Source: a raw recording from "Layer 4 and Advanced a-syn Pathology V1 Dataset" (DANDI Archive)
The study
Alpha-synuclein preformed fibrils, which seed Lewy-like aggregates, were injected into mouse primary visual cortex (V1), and neuronal calcium was imaged there in vivo months later. The Thy1-jRGECO1a mice cover an advanced stage, 11-13 months after injection.

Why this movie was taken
It is one of many recordings collected to follow V1 activity, not chosen for its content, and may be uneventful. It is a spontaneous run (no stimulus times given) from live mouse 1235, 11 months after injection; whether it received fibrils or was a control is not stated. Two-photon imaging of jRGECO1a, a red calcium indicator in excitatory neurons that brightens when they fire; it does not label aggregates. Left: fluorescence, fixed contrast. Right: same field, dF/F above each pixel's 30th percentile in this clip, 0% (black) to +45% (white); fine speckle is noise and embossed edges are tissue motion. The clip is 59.6 s, 150 frames about 0.4 s apart, from raw frames 1120-1719 of 3000 (10 Hz). Four raw frames are averaged per frame, with rigid alignment and smoothing in time and space, so brief or faint events are blurred. Bleaching is not corrected. Scale not recorded; the picture may be rotated or mirrored.

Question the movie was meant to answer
What calcium activity, if any, occurs in this field without a recorded stimulus, and where and when?

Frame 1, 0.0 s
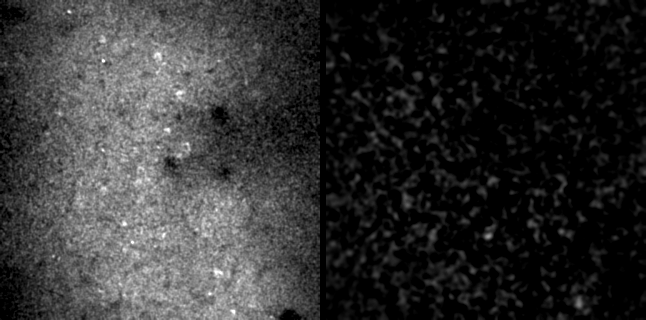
The field is a patch of living mouse visual cortex in which excitatory neurons carry jRGECO1a, whose fluorescence rises when calcium binds it. Spikes open voltage-gated calcium channels; calcium enters within milliseconds, and buffers and pumps clear it more slowly. In Thy1-jRGECO1a lines the signal halves about 0.11-0.18 s after a visual response ends (PMC6181368), so a glow lasting seconds needs continued firing or another cause. Without a recorded stimulus, transients would reflect ongoing cortical input, local recurrent excitation and the animal's arousal. In other work, nine months after striatal fibril injection, layer 2/3 neurons in somatosensory cortex were more active and more synchronous (PMC8643497), which is why activity is followed this late, but this animal's treatment is not stated.

At this moment most neurons appear quiet. Intermingled dendrites and axons, the neuropil, probably give the diffuse glow, with few cell bodies standing out. A few small rings near the middle fit somata with indicator in the cytoplasm and little in the nucleus. The compact bright spots could be small somata, processes, lipofuscin, or jRGECO1a trapped in lysosomes, a known feature of these lines that adds unresponsive background (PMC6181368). The round dark gaps are probably blood vessels, which hold no indicator and shade tissue beneath them. On dF/F, one soma-sized spot below the centre and a fainter one near the lower edge rise above the speckle; they may be weakly active cells, but one frame cannot separate a transient from noise.

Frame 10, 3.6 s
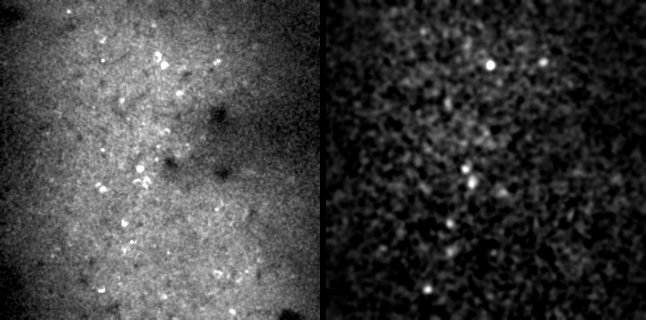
Several excitatory neurons become active nearly together, turning a quiet patch into a sparse, loosely synchronous spontaneous event. One soma in the upper field, beside a dimmer ring-shaped cell, leads: it is bright by 3.2 s and stronger at 3.6 s. By then about half a dozen others have joined, including a close pair left of the central vessel and single cells lower down, while most of the field stays near baseline.

The neuropil around the upper and central cells also rises faintly, so shared synaptic input, perhaps from an arousal change or a spontaneous cortical up-state, probably pushed the most excitable cells to fire. Near-simultaneous onsets at scattered sites give no clear travelling direction at this sampling. A small focus shift may contribute, because rings near the vessel dim meanwhile.

The two weak spots noted at 0.0 s did not persist and may have been noise.

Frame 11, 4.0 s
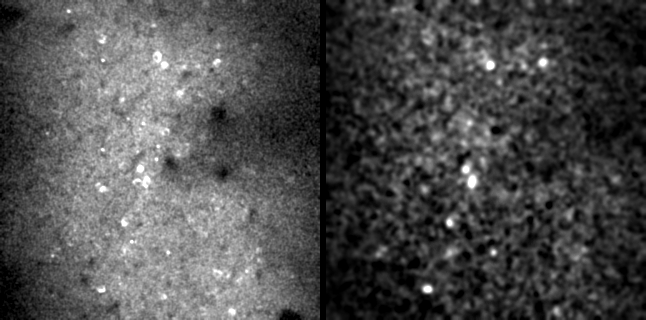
The spontaneous event is still building: the same excitatory neurons gain calcium, and the surrounding neuropil now rises with them. The close pair beside the central vessel, the soma at the upper right and the cell near the lower left all brighten, and a small spot below the centre, barely visible at 3.6 s, joins. The early-leading upper soma has stopped climbing and looks slightly dimmer. Because jRGECO1a rises within a few hundred milliseconds of a spike, the continued growth probably reflects further spikes adding calcium faster than pumps remove it, though temporal smoothing also stretches the rise.

The faint neuropil glow has spread over much of the field, which favours shared synaptic input over a few independently firing cells; a small focus or brightness change could add to it. Recruitment stays selective, with most tissue showing no strong somatic transient, and the weak patch right of the pair fades, so it may not have been a firing cell.

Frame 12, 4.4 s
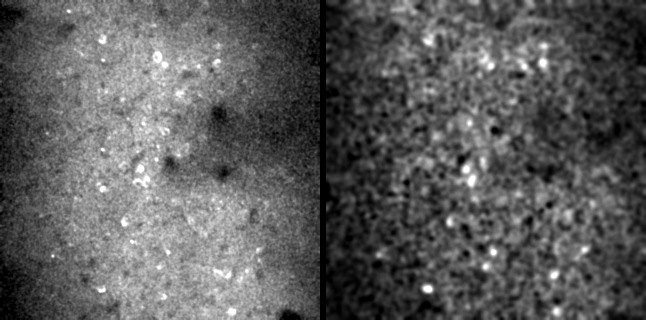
The spontaneous event reaches its neuropil peak and passes from its first participants to a second set of cells. The early upper soma, the close pair beside the central vessel and the cell below them stand out less, so their firing has probably slowed and pumps and buffers are now clearing calcium faster than spikes add it. The upper-right and lower-left cells stay bright.

Meanwhile the small spot below the centre strengthens, and new soma-sized signals appear beside it, farther right in the lower field, near the lower edge and in the upper left and upper right. Neuropil signal rises across the whole field to about 13% above baseline, somewhat more in the upper third than below, which fits widespread synaptic input bringing later cells to threshold. The new sites are scattered above and below, so this is staggered recruitment and not a clear wave.

The tissue has also shifted, probably in depth: vessel and other dark outlines changed between 3.2 and 4.0 s, and dark edges flank the pair. That shift could have boosted the rise, but it was nearly complete before this handover, so later cells joining is better explained by firing.

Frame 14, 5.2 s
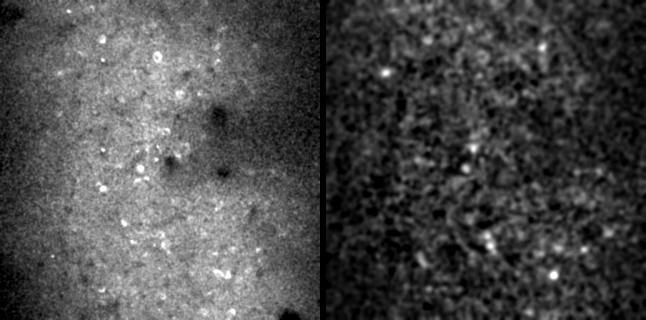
The spontaneous event is ending: calcium is falling in most recruited neurons and, by 5.2 s, in the neuropil, so shared synaptic drive has probably dropped and clearance now outpaces spike-driven entry. The lower member of the pair fades fastest, losing more than half its signal by 4.8 s, while the upper-right soma and the lower-left cell dim more gradually through 5.2 s. The neuropil and the cell near the lower edge stay raised until 4.8 s and then drop. Because the indicator itself can halve in under 0.2 s, the slower fades probably include a few late spikes.

A few cells outlast the event. The lower-right cell stays bright throughout, which favours real firing there, and the pair's upper member fades more slowly. A neuron just above the upper-right soma is strong at 4.8 s, a soma-sized signal in the upper left appears then and persists, and a small spot just above the pair appears only at 5.2 s. These may be late-firing cells.

The tissue remains displaced, as faint embossed curves near the spot below the centre show, but it moves little from 4.4 to 5.2 s. The broad fall is therefore more likely a fall in calcium than a loss of focus.

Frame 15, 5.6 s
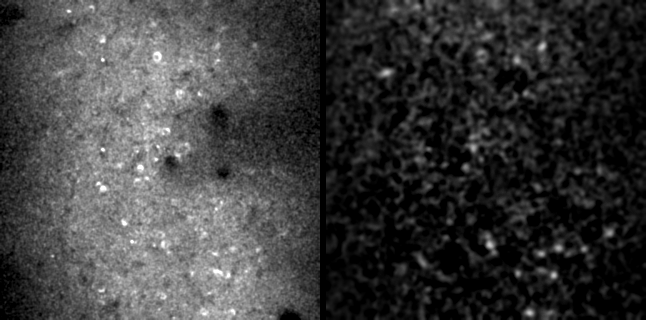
The network is settling back toward its quiet state: neuropil signal falls across nearly the whole field, and calcium drops in most of the cells that had outlasted the event. The lower-right cell, the brightest at 5.2 s, loses much of its signal by 5.6 s, as do the pair's upper member and the upper-left cell. Their firing has probably slowed or stopped, leaving pumps and buffers to clear calcium within a few hundred milliseconds, as jRGECO1a decay allows. The spot just above the pair dims too, so it was brief at most.

Clearance is uneven. The cells below the centre remain raised, and a few small sites in the lower right hold modest signals, perhaps from residual calcium or a few late spikes. A weak new spot there is too faint to call firing.

The embossed curves have mostly faded with the calcium signal, yet the tissue is still displaced to nearly the same degree as at 5.2 s. Because neuropil and somata fall while the focal plane barely changes, this return to quiet is unlikely to be a motion effect.

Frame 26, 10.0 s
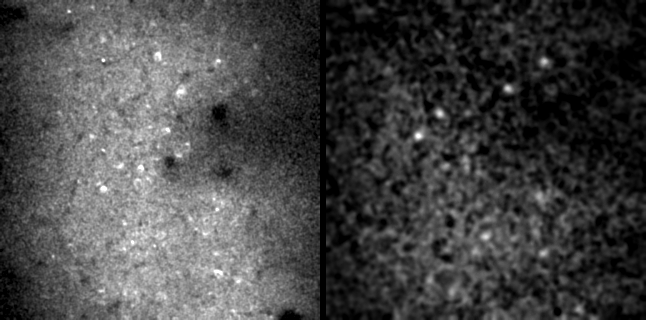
The network returns to near-silence, then produces a second sparse spontaneous event with a different order of recruitment. By 6.4 s the neuropil is dark on dF/F and one lower-field neuron begins firing almost alone. It peaks near 7.2 s with a matching bright soma, then is gone by 8.0 s, so little shared drive seems needed for this burst. A lower-right cell that held modest signal at 5.6 s also flares at 7.2 s.

By 8.0 s the pair beside the central vessel, the upper-right soma, the upper of two neighbouring cells below the centre and the lower-left cell are active together, with a faint neuropil rise suggesting common input. Within the pair, the upper cell is brighter first and the lower by 8.4 s. The lower-left cell stays bright through 8.8 s while the tissue drifts back to its earlier plane, so its signal here is hard to blame on displacement. The pair's repeated transients likewise favour real firing. Most have decayed by 9.2 s.

At 10.0 s neuropil rises again, about twice as much in the lower field as in the upper, while four scattered upper cells light up. Another volley is starting, and tissue outlines hold steady, so this rise probably reflects synaptic input.

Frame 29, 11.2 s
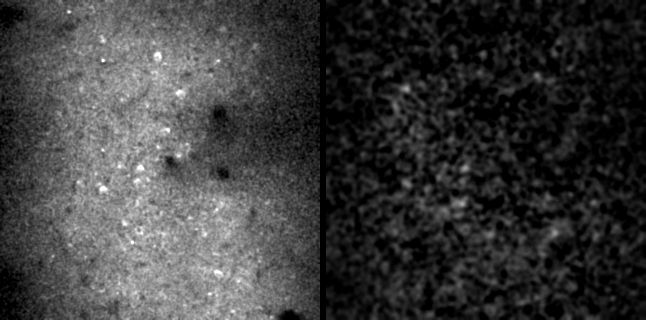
The third spontaneous volley peaks and ends within about a second. At 10.4 s neuropil calcium reaches about 12% above baseline in the lower field but only about 6% in the upper, which fits brief shared synaptic input arriving mainly on the lower side. The four upper neurons are not sustained together: three already dim while the leftmost stays bright, and all are faint or gone by 11.2 s. Their firing has probably stopped, with pumps and buffers clearing the calcium.

The cell below the centre that fired near 8 s follows a later course, strengthening at 10.4 s, staying bright at 10.8 s and falling toward baseline by 11.2 s. This offset again suggests that each cell's own inputs and excitability shape its timing within a common event. The upper member of the central pair also rises again at 10.8 s.

By 11.2 s the neuropil has fallen by half and only weak spots remain, too faint to call firing. Tissue outlines stay steady from 9.6 to 11.2 s, so this volley is one of the cleaner cases of a neuropil rise and fall without displacement; the cap-like somata are probably their resting appearance.

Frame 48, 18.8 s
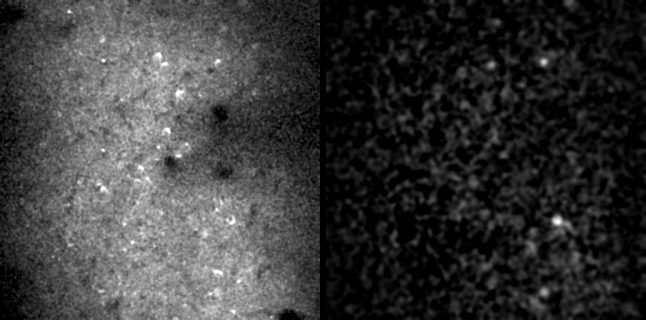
The network falls quiet, then produces a brief shared event near 13.2 s and a longer one near 16.8 s, with scattered single-cell firing between. At 12.4 s almost nothing is active. At 13.2 s neuropil calcium rises, mostly in the upper and middle field, and a neuron above and left of the central vessel fires; by 13.6 s the soma beside the ring-shaped cell has taken over, and by 14.4 s both are dim. At 15.2 s an upper-left neuron and a lower-edge neuron are bright while the neuropil is very dark, so these cells can fire with little broad synaptic drive, as one did near 7.2 s.

From 16.0 s neuropil calcium rises in the lower field, reaching about 10% above baseline at 16.8 s, and a neuron just below the central pair peaks near 17 s with several lower-right cells. This fits shared input that brings selected cells to threshold. By 18.8 s the neuropil has dimmed, but one lower-right neuron, faint at 15.2 s, has stayed bright since 16.8 s. It probably kept spiking, since the indicator would otherwise fade well within a second, and tissue outlines are steady over these two seconds. The upper-right and lower-edge cells also reappear where they were raised at 15.2 s, favouring repeated firing over noise.

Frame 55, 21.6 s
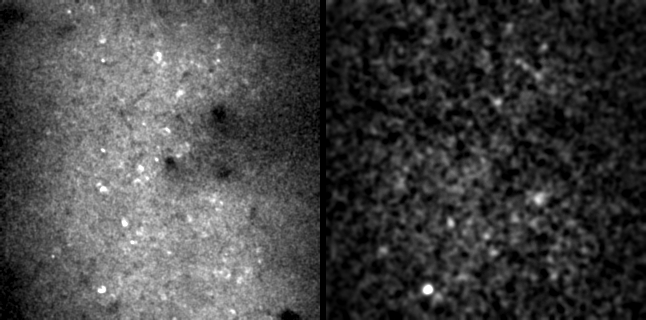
The network completes its event, goes quiet, then becomes active again as the tissue moves. The lower-right neuron loses most of its calcium between 19.2 and 20.0 s, so clearance has probably overtaken spike-driven entry. Between 20.0 and 20.8 s vessel and other dark outlines then change much as they did near 4 s, a shift probably in depth and perhaps caused by an animal movement, which is not recorded here.

The lower-left neuron, seen earlier near 4 and 8 s, lights up during this shift and stays intensely bright through 21.6 s while the neuropil is at first still dark. The displacement has probably brought more of its soma into focus, although it fired near 8.4 s with the tissue back in place, so spiking may contribute. The soma beside the ring-shaped cell at 20.4 s and another below and right of it at 20.8 s also become strong, and both fade within about a second, as brief bursts would.

Neuropil calcium rises through the middle and lower field at 21.6 s, and a broader signal below and right of the central vessels builds with it. Shared synaptic input is probably arriving, because the tissue outlines change little between 20.8 and 21.6 s.

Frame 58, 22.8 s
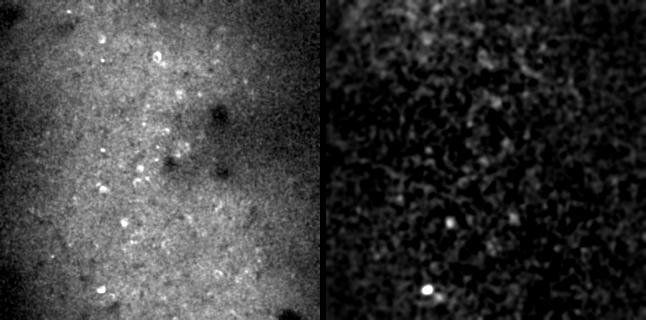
The shared event near 22 s ends while the tissue stays displaced. Neuropil calcium in the middle and lower field is still raised at 22.0 s, falls by 22.4 s and is largely dark by 22.8 s, so the shared synaptic input has probably ebbed. The broad signal below and right of the central vessels fades almost completely between 22.0 and 22.4 s, as clearance after a brief burst would allow.

The lower-left neuron remains intensely bright, now for about two seconds. A single transient should have decayed long before this, so the choice is between repeated spiking and a soma held in a more favourable plane; since it brightened as the tissue shifted and the tissue has not returned, both probably contribute. A faint neighbouring spot could be a process or a second cell.

A soma between this cell and the central vessel strengthens as the neuropil falls, just as the displacement grows slightly, and it also appeared with the shift near 4 s. Its late rise is therefore better explained by focus than by late firing. The upper edge stays diffusely raised while the rest darkens, perhaps weak regional input.

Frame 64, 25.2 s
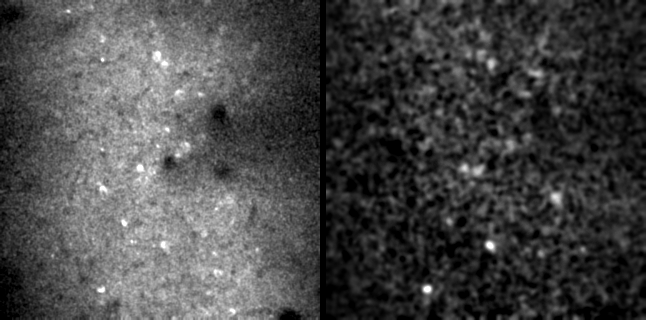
The network passes through isolated firing, then enters another shared event. While the middle and lower neuropil is mostly dark and the upper field stays weakly raised, the soma beside the ring-shaped cell brightens at 23.2-23.6 s, a lower-right cell at 24.0-24.4 s and one near the upper edge at 24.4 s. Each dims within about a second, as brief bursts would.

The lower-left neuron has been bright for more than four seconds with little decline, about 1.6-1.8 times its surroundings in fluorescence, while its dF/F sits at the display ceiling. Such a plateau outlasts indicator decay by far, so it probably combines continued spiking with the shifted plane. The soma between it and the central vessel fades as the displacement eases after 23.2 s, which fits focus more than late firing and clearance.

A site left of the central vessel rises from 24.4 s, and a cell below the centre, the lower of the two neighbours, from 24.8 s. By 25.2 s that cell is strong, others join and the neuropil rises broadly, so shared input is probably recruiting them. The tissue shifts little in depth meanwhile, so motion explains this synchrony less well than it explains the long lower-left signal, though a slight sideways drift could add some.

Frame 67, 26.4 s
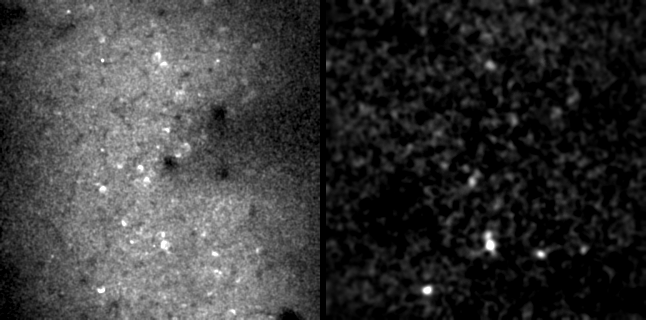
The shared event peaks and ends within about a second, and its participants hand over as before. Neuropil calcium is highest at 25.6 s, especially across the upper and middle field, then falls to near-dark by 26.4 s, so shared synaptic input has probably ebbed. The site below and right of the central vessels, also active near 21.6 s, is gone by 26.0 s, fitting clearance after another brief burst.

Later cells outlast the neuropil. Two lower-right neurons, one of them already active at 24.4 s, are strong at 26.0 s; that one stays bright while the other fades. The lower cell below the centre remains intense, and the neighbour directly above it, active near 8 and 10.4 s, joins by 26.0 s, so two somata fire here. Left of the central vessel, the pair's upper member dims as the lower one takes over.

The lower-left neuron is still bright after 5.6 s and holds a constant level while the displacement roughly halves between 25.2 and 26.4 s. Continued spiking therefore probably supports part of this signal. The same modest return of the tissue could sharpen some outlines, but it is too small to account for the whole neuropil drop.

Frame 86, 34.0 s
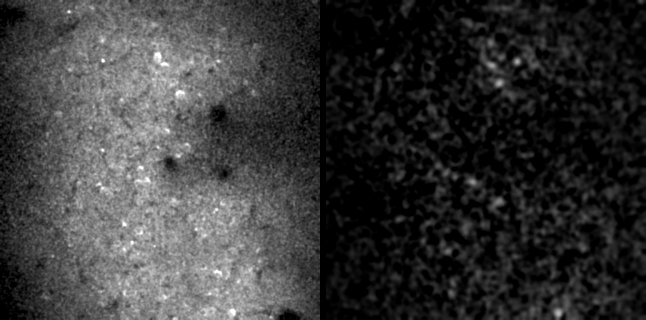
The network falls back to near-silence, the tissue returns to its earlier plane, and the long-bright lower-left neuron finally switches off. Its fluorescence is still about 1.6 times its surroundings at 28.8 s, when the displacement has vanished, so firing probably sustained its last second or more. It then falls over roughly a second and a half and is gone by 30.4 s, slower than the indicator's own decay, as a tapering discharge would be. The lower cell below the centre fades from 26.8 to 28.4 s, while a separate soma just beneath it peaks near 28.0 s.

Activity then returns sparsely, with stable tissue. At 29.6 s the soma beside the ring-shaped cell fires strongly with almost no neuropil signal. At 30.4 s two other upper neurons brighten while neuropil rises locally in the upper field, fitting weak regional input. After near-silence at 31.6 s, an upper neuron right of the ring-shaped cell and a lower-field cell are bright at 32.8 s. The lower-field cell was also weakly raised at 30.4 s, favouring repeated firing.

By 34.0 s both have dimmed and only weak signals remain near the ring-shaped cell, central pair and lower edge. Lower-field neuropil is slightly raised, too little to call a new volley.

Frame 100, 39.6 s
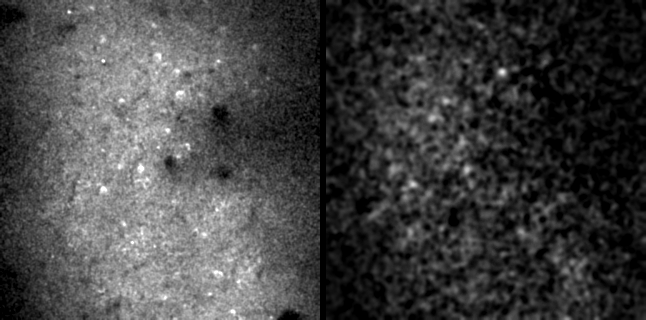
Single-cell firing gives way to a shared event near 36.4 s and then to the start of another. At 34.8 s a single lower-field neuron, the one active near 7.2 s, is intensely active while neuropil is almost black, so local or intrinsic drive may be enough. Between 34.8 and 35.6 s the tissue shifts as it did near 4 and 20 s, though less. The soma just below the ring-shaped cell becomes very bright with this shift and stays so through 37.2 s, and the soma between the central vessel and the lower-left neuron reappears. The first also fires in stable tissue, as at 29.6 s, so it is probably active; the second may only have moved into focus.

Neuropil calcium rises over the whole field by 36.4 s, to about 5% above baseline, then lingers in the lower right. The upper-right neuron peaks at 36.4-36.8 s as the tissue returns, suggesting shared synaptic input reached it late. By 37.6 s activity has passed to the central pair's lower member and a lower-right cell. At 38.8 s only a cell below the centre remains.

At 39.6 s neuropil rises across the left and middle field, with one distinct soma below and right of the ring-shaped cell and several weak spots. A new shared volley is starting, and steady tissue outlines make a focus effect unlikely.

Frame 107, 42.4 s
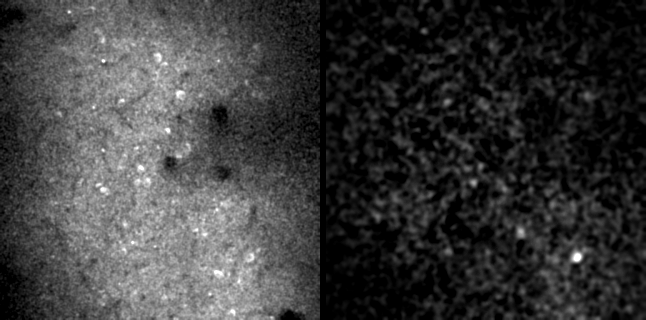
The volley beginning at 39.6 s becomes a shared event, and activity passes between cells over about three seconds. By 40.0 s several neurons rise together, including two in the upper-middle field and one left of the central vessel. The soma active at 39.6 s dims, then fires again, peaking near 41.2 s, so one event can recruit the same cell twice. Its neighbour just below the ring-shaped cell is brightest at 40.8 s and mostly cleared by 41.6 s, as after a brief burst.

Neuropil calcium becomes confined mainly to the upper field by 40.8 s, about 8% there against 2% below, then that region dims while the lower field rises, so synaptic drive may have shifted regionally. Tissue outlines stay close to constant, which makes a tilt in focus less likely, though a small sideways jolt near 40.4 s leaves it possible. The central pair's lower member peaks at 42.0 s. A lower-right neuron appears by 41.6 s and is strong from 42.0 through 42.4 s as the upper field darkens, probably through continued spiking.

The faint strand linking the upper-middle cells could be a process, but the evidence is too weak to trace it to one neuron.

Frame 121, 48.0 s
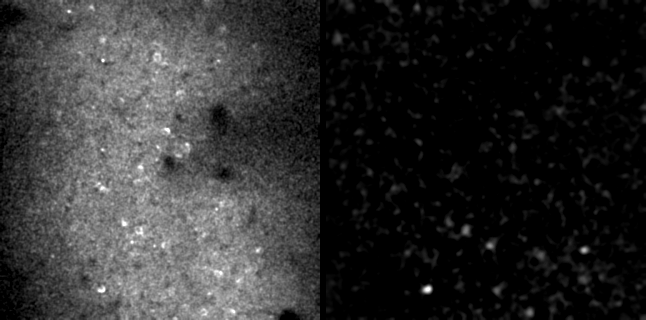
The network produces two more shared events, near 44.4 and 46.8-47.2 s, the second together with a tissue shift. The lower-right neuron is mostly cleared by 43.2 s, when a soma left of the ring-shaped cell fires almost alone. At 44.4 s neuropil calcium rises in the upper and left field with several cells, while the tissue is steady. A neuron right of the ring-shaped cell and one at the upper edge outlast it, staying bright at 45.2 s, when a lower-field cell is also active. By 46.0 s most have dimmed.

Between 46.0 and 46.8 s the tissue shifts as it did near 4, 20 and 35 s, neuropil rises broadly, and the soma beside the ring-shaped cell fires. The strongest signals then lie in a lower-left group: the lower-left neuron, the soma above it, a cell below the centre and the neuron that fired alone at 34.8 s. The first two have appeared with earlier shifts, so focus probably adds to this group. By 48.0 s the neuropil is almost black, so shared input has probably ebbed, yet the lower-left neuron stays intense as the tissue returns, which favours late spikes.

The changing recruits argue against one fixed ensemble, though some of the change reflects the plane being imaged. Branching signals near the ring-shaped cell and central vessel could be processes or motion.

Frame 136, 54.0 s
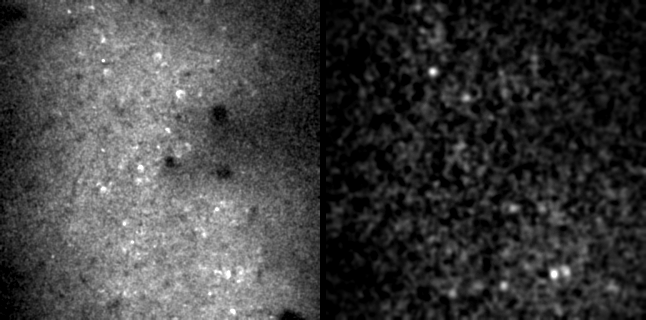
The event ends, the network goes nearly silent apart from one weak regional rise, and a stronger shared event is then under way. The lower-left neuron is dimmer at 48.8 s, with the tissue back in its earlier plane, when a lower-edge neuron fires late; both are nearly off by 50.0 s, so clearance has probably overtaken spiking.

At 51.2 s neuropil calcium rises mainly in the upper field, but only one soma, below and left of the ring-shaped cell, stands out. This fits modest synaptic input that brings few cells to threshold. It fades by 52.0 s, and the field is almost dark at 52.8 s.

By 54.0 s neuropil rises broadly. Two adjacent lower-right neurons and an upper-left neuron are bright, with weaker signals elsewhere. One of the lower-right neurons was faintly raised from 51.2 to 52.8 s, perhaps sitting closer to threshold before the shared drive arrived. Vessel and other dark outlines hold steady from 51 to 54 s, so this event's synchrony is unlikely to come from a focus shift.

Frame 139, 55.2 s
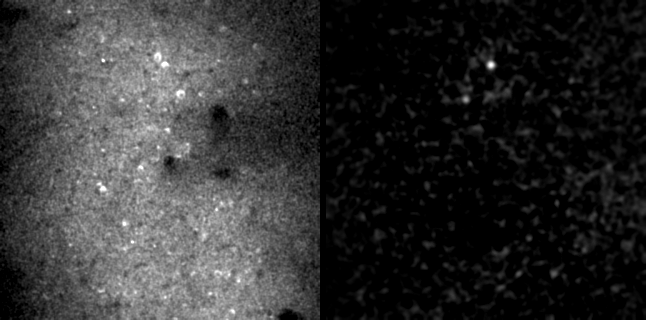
The shared event near 54 s ends and one late neuron fires as the rest of the network falls quiet. Neuropil calcium is still raised at 54.4 s, drops by 54.8 s and is almost black by 55.2 s, so shared synaptic input has probably ebbed.

The recruited cells clear at different rates. The upper-left neuron and the right member of the lower-right pair fade first, while its left member stays intense through 54.4 s and is much dimmer by 55.2 s, perhaps because it fired more or longer. A soma below and left of the ring-shaped cell peaks around 54.4-54.8 s, then dims. The soma just below the ring-shaped cell, weak at 54.8 s, becomes strong at 55.2 s. It is the most repeatedly active cell so far, bright in about ten earlier bouts since 3.2 s, some inside shared events and some, as at 29.6 s and now, with little broad drive.

The ring opens and tissue outlines change slightly, far less than near 4 or 20 s, so a small axial shift may sharpen this late rise but is unlikely to produce it or the neuropil drop.

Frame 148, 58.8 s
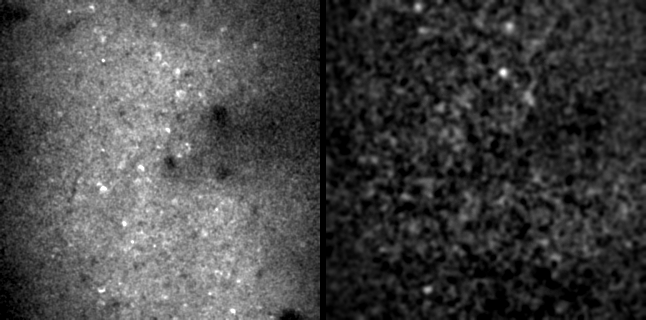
The network goes nearly silent, then neuropil calcium creeps up region by region before a strong shared event begins. The soma just below the ring-shaped cell is faint by 56.0 s and gone by 56.8 s, as calcium clearance after a brief burst would allow. Neuropil then rises weakly, by only 2-4%, in the lower right at 56.8 s, across most of the field by 57.6 s, and by 58.4 s mainly in the middle and upper field, with the lower edge dark. This could be regional input arriving in sequence, although such small changes are uncertain. At 58.8 s it nearly doubles over most of the field, so a broad drive is now probably arriving.

Somatic recruitment stays selective: a lower-field and an upper-left neuron are raised at 57.6 s, and the lower-field one is much dimmer by 58.4 s. At 58.8 s the soma below and right of the ring-shaped cell, active at 39.6 and 41.2 s, fires strongly, with weaker cells near the upper edge and the lower-left neuron again. That neuron now rises without a clear tissue shift, which favours real firing. A forked signal beside the central vessel lasts from 58.4 to 58.8 s, perhaps an active dendrite, though vessel or tissue motion remains possible.

